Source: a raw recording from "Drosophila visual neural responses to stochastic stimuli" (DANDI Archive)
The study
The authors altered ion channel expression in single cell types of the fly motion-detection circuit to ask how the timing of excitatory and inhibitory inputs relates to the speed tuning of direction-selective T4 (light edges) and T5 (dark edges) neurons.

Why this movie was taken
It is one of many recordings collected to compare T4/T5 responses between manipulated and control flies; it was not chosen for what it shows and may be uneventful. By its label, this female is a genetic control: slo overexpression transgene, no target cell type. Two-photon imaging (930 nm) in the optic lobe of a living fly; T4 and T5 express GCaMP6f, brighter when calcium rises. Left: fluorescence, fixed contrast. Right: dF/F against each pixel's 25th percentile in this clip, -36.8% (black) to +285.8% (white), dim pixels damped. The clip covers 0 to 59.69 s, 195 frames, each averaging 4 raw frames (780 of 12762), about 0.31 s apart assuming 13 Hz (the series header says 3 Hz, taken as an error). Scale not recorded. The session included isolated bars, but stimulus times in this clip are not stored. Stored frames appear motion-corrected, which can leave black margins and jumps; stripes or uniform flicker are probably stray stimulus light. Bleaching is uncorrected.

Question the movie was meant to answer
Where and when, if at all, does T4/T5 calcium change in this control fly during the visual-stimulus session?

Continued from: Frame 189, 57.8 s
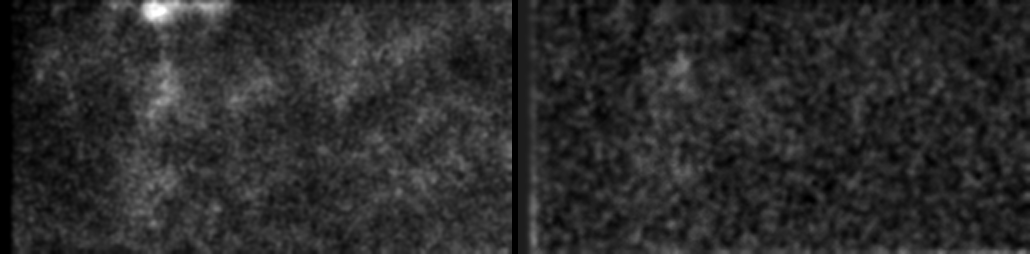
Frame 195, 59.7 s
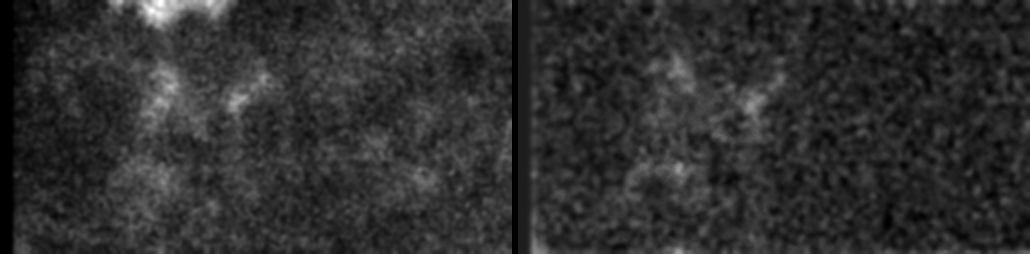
Calcium is building again in the first cluster, fork and deeper network, the same T4/T5 groups that were active from 8 s and around 35 s, and the clip ends before the response resolves. The first cluster climbs to about 70% dF/F from 58.8 to 59.4 s. The fork joins from 58.5 s, has a raised outer arm and a faint, broken link to the first cluster by 59.1 s, and reaches about 75% at 59.7 s. Deeper in, a diffuse rise condenses over the network's site into a small spot by 59.4 s, with a faint arc beside it at the end, at almost 50% on average.

Staggered starts and persistence in place fit sustained or repeated drive to neighbouring cells. Voltage-gated calcium channels in these processes would then admit calcium faster than it is cleared. The far side stays low after its brief rise near 57 s, which supports a local response. Several other flies recorded in the same kind of session are also active at this time, so a visual cause is likely, though the stimulus itself is not stored. The edge cluster thickens slightly at 59.7 s, so tissue movement may still enhance the rise.

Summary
T4 and T5 neurons compare excitatory and inhibitory inputs with different delays, so each favours edges moving in one direction. Depolarisation opens calcium channels and GCaMP6f brightens, then calcium is cleared and the signal falls. In this control fly, calcium alternates between rest and activity. A band at the tissue corner peaks at 0.3 s, then the neuropil rests. From 8.0 s many processes rise together. A wave then crosses from the network's outer side to the fork and far border between 11.4 and 12.6 s, followed by a plateau of about 20% dF/F across the field. A second wave crosses in the same direction at 23.7 to 24.9 s, and the plateau falls. After a weak rise at 28 to 31 s, activity resumes at 32 s. A wave runs the opposite way at 34.2 to 35.1 s and another at 46.5 to 47.4 s, before the field returns to its starting level by about 52 s. A new onset at 56.9 s is unresolved at 59.7 s.

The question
The movie answers this well for place and time. The main sites are the first cluster, fork, deeper network and far border, with briefer responses in the oblique band. The clearest frames are 8.0 to 14.5 s, 23.7 to 24.9 s, 32.9 to 36.3 s and 46.5 to 47.4 s. The waves cross a quarter to two-fifths of the imaged width while the tissue moves by only a few pixels, so brain movement does not explain them. In five other flies from the same kind of session (four controls and one with cac RNAi in CT1), the main peaks fall within about 1.5 s of 12.3, 24.6, 35 and 47 s, except for one peak at 48.9 s. These are therefore very probably responses to a shared stimulus sequence, although stimulus times and identity are not stored. The change at 3.7 s is probably movement. The rises at 26.5, 28 to 31 and 50.8 s have no clear counterpart and may be spontaneous. The true direction on the screen and the speed tuning cannot be read, and one control clip cannot show an effect of slo.

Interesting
First, the waves reverse. At 12 and 24 s calcium passes from the network side to the fork and border side, and at 35 and 47 s it returns. At 24 and 47 s it also takes different paths, nearer the far border and then less deep. Edges moving in opposite directions, read out by T4/T5 subtypes ending in different lobula plate layers, would do this. I am confident of the reversal, and much less of the subtypes. Aligning traces with the stimulus record and mapping receptive fields would test it.

Second, a plateau of about 20% outlasts the first two waves and falls over 2 to 4 s after the second and fourth. It could be sustained drive from a stationary pattern, out-of-focus calcium or partly stray light. The slow fall favours calcium. Confidence is moderate. A calcium-insensitive marker recorded with the same display would separate these.

Third, the edge cluster is bright throughout, and its dF/F changes mainly follow tissue shifts. It could be densely labelled processes that these stimuli do not drive, or have high resting calcium. Confidence is low because the tissue border cuts it. A shifted field and full-field motion would help.

